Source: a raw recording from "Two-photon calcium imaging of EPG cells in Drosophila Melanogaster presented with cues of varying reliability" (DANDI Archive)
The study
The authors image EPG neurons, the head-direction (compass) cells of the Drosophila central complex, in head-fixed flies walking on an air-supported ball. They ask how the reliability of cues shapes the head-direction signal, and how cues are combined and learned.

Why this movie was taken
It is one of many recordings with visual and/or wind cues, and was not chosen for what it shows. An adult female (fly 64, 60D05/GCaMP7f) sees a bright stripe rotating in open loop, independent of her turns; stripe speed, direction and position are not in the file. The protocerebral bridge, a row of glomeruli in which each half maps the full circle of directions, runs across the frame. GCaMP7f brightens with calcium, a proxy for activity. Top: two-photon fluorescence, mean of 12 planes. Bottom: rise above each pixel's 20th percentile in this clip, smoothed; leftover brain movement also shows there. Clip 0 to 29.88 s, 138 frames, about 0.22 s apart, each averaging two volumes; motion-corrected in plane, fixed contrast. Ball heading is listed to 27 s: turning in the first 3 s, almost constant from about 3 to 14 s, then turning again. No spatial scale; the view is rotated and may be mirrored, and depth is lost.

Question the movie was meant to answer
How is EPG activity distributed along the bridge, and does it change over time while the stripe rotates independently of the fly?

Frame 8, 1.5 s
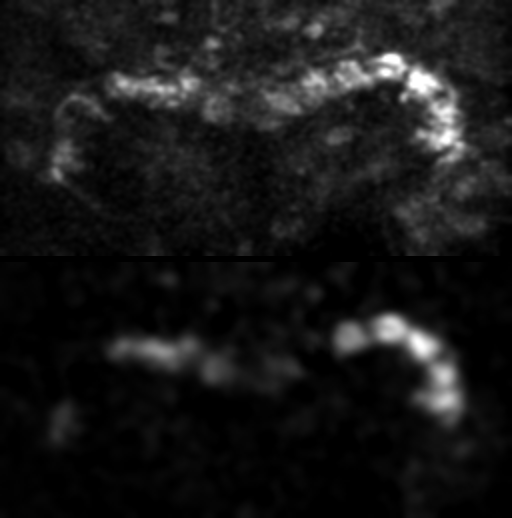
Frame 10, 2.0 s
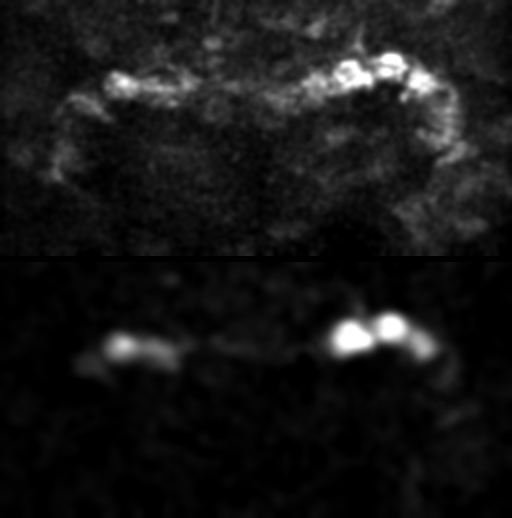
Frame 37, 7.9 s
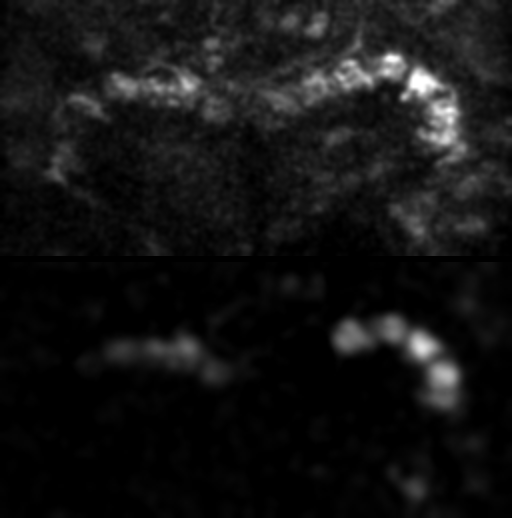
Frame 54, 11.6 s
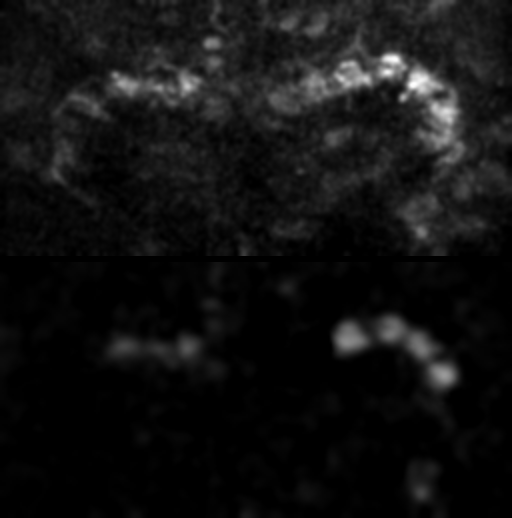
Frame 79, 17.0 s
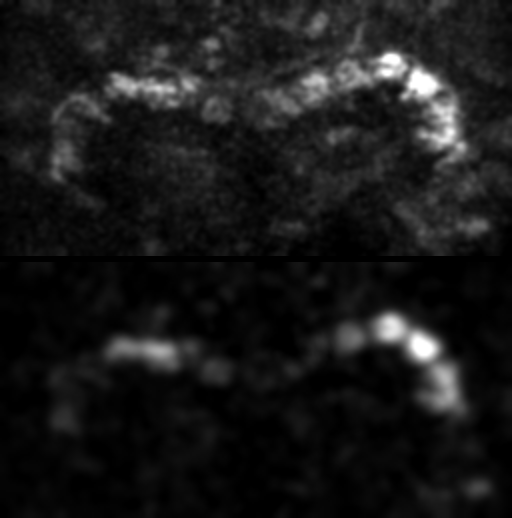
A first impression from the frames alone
A standing component may coexist with the circling bump, and its favoured sector changes near the time the fly resumes turning. Seen: from about 3 to 14 s the outer arm of the brighter half keeps calcium while the bump visits the inner glomeruli (4.1, 5.0, 6.8, 10.0, 10.9, 12.6 s). Matching headings in the fainter half keep a weak patch at 10.0 and 10.9 s. By 16.1 s the outer arm is silent, and later activity is concentrated at the bend and inner glomeruli. Background: ball heading is almost constant from about 3 to 14 s. Inference: EPG activity could be a sum of a rotating visual bump and a stationary internal heading estimate that stays put while she does not turn, instead of one bump that either follows or ignores the stripe. Against it: the ball turns only about 10° by 16 s, much less than the sector change, so a state switch or heading-specific visual drive is also possible.

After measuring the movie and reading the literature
Fly compass bump lingers while the stripe circles
While a stripe circled a fly at about half a turn per second, the fly's compass signal made no net turn in 8 of 15 stripe cycles and lingered in one sector, then slipped round and lingered in another; whether a second, stationary signal is hidden in it is not settled.

What this movie cannot show comes first. Stripe position, an independent decay constant for the calcium reporter and any silencing are missing, so cause is inferred. The one test able to reveal a second, stationary bump is weak.

What is seen is an uneven bump. The activity beats at 0.516 Hz. In 8 of 15 stripe cycles the compass vector makes no net turn on either half of the bridge; in 3 of 15 both halves make a full turn. The held cycles form two runs: five while the ball is still, near 285 degrees, and three after 21 s, near 105 degrees, while the ball moves 20-31 degrees per cycle. In the first run the outer right arm never falls to its floor (0.41-0.46 dF/F at the low points of 3-8.8 s); in the second the bend and inner glomeruli behave so. The matching glomeruli of the left half change together with the right, so local drift is unlikely, though two cell-body boxes on the right co-vary moderately. The arm is not silent from 16 s, as first read; it peaks again near 17 and 19 s.

The reading as a rotating visual bump plus a standing heading is not supported, but an additive part is not excluded. Allowing for decay (0.3 s), activity left behind in 3-13 s is 0.08 against 0.05 elsewhere, where simulated additive bumps leave an excess near 0.3. Against my preference for one bump: the excess is larger in the full-turn window (0.19 against 0.02), stays at 0.12-0.19 in 20-27 s, rises if decay is faster than 0.2 s, and rests on 1-11 frames. Fits do not separate the models fairly. The second half of the proposal, that the standing angle is tied to the ball, fails more plainly: no significant relation in 0 of 4 movies by 3-s changes (that is, none of four), and the angle moves about 180 degrees for a ball change of tens.

Held cycles also occur in 1 of 7 cycles of this fly with a slower stripe, 9 of 15 in fly 62, and 4 of 12 printed in fly 66; the two-direction sequence is in 1 of 4 movies.

Could processing make it? Averaging two volumes spans about 40 degrees of stripe travel per frame, so a quick hop and a fade look alike. The 12-plane mean hides depth movement. The display baseline is set within the clip; I used the upper panel, but my normalisation is also within the clip. None of these readily makes net turn vanish on both halves, but a 30-s excerpt cannot show how common it is.

The nearest paper opened is the source, PMC12321575: bumps follow or ignore cue shifts. Its Extended Data Fig. 7 was not visible to me, and three earlier fly papers could not be opened.

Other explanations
(1) Rotating visual bump plus a standing bump, about 0.2. For: the cycle mean moves while the stripe-locked phase stays; excess at 20-27 s. Against: small excess in 3-13 s at tau 0.25-0.5 s; counter-rotating term. 
(1b) The standing part is a heading estimate that follows the ball: against it, 3-s changes of angle against ball give r -0.43 (p 0.19), 0.04, -0.04, 0.10 in 4 movies; the angle stays 100-109 deg through three cycles with 20-31 deg of ball movement each, and moves by about 180 deg while the ball changes by tens. Fly 62's cycle mean drifts from 284 to 269 deg over two still cycles. For it: in the main movie the angle fits ball heading better than time-shifted heading, but for both signs (0.41 and 0.34 against 0.16-0.17), so it gives no direction; and all five fully still cycles here were held. 
(2) Heading-specific visual gain, about 0.2. For: held-out R2 nearly equal to rotating plus static (0.51 against 0.55, 0.47 against 0.48). Against: arm mean dF/F 0.86 in 3-8.8 s against 0.33 in 15-20.8 s with nearly equal stripe-locked amplitude (74 and 77); the sector changes mid-movie, so a fixed blind spot in the display does not suffice. 
(3) Drift, z-motion or bleaching, about 0.05. Against: match at ring-equivalent glomeruli of both halves. For: two right-hand boxes of cell bodies or fibres co-vary with the arm (up to 0.65 and 0.58), and one-plane-deep movement cannot be checked in a 12-plane mean. 
(4) Calcium lag behind a uniformly turning bump: not enough alone; a simulated uniform bump gives no sector bias (excess 0.01 at tau 0.3 s), and net turn is absent in 8 of 15 cycles.

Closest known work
Nearest opened: PMC12321575, same data and preparation; after 120-deg cue shifts the bump sometimes follows and sometimes does not move, weighted by cue informativeness. Left as new: cycle-by-cycle hold and slip under a continuously fast stripe, and the change of held sector. 
PMC11365315 (opened by keyword): ring attractor model, averaging at small conflict and winner-take-all at large; model only. 
PMC3866453 (opened by keyword): rodent model of a visual against internal packet in a stationary agent; no rotating cue in fly. 
PMC5440168 (opened by keyword): one EPG bump per bridge half; accounts for paired patches. 
PMC4704792, PMC7753972 and PMC8115876 could not be opened, so the key earlier fly papers on landmark conflict are untested and may already show this.

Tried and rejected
Ball tracking of the standing angle, gain +1 and -1 and by 3-s changes: no consistent relation. Off-bridge boxes as a drift source: partial covariation on the right only. Rotating-plus-static fit as proof: no better than one bump. Far-from-bump residual: detects simulated additive bumps, but in the data is kernel-dependent, on few frames, and larger in the full-turn window than in the held one; treated as weak. 'Stillness makes the bump hold': all 5 fully still cycles here and the 2 in fly 62 (6.0 and 8.0 s) were held, but so were cycles with 20-122 deg of ball movement; noticed after the fact, not claimed. Fly 65 not traced; closed loop not opened.

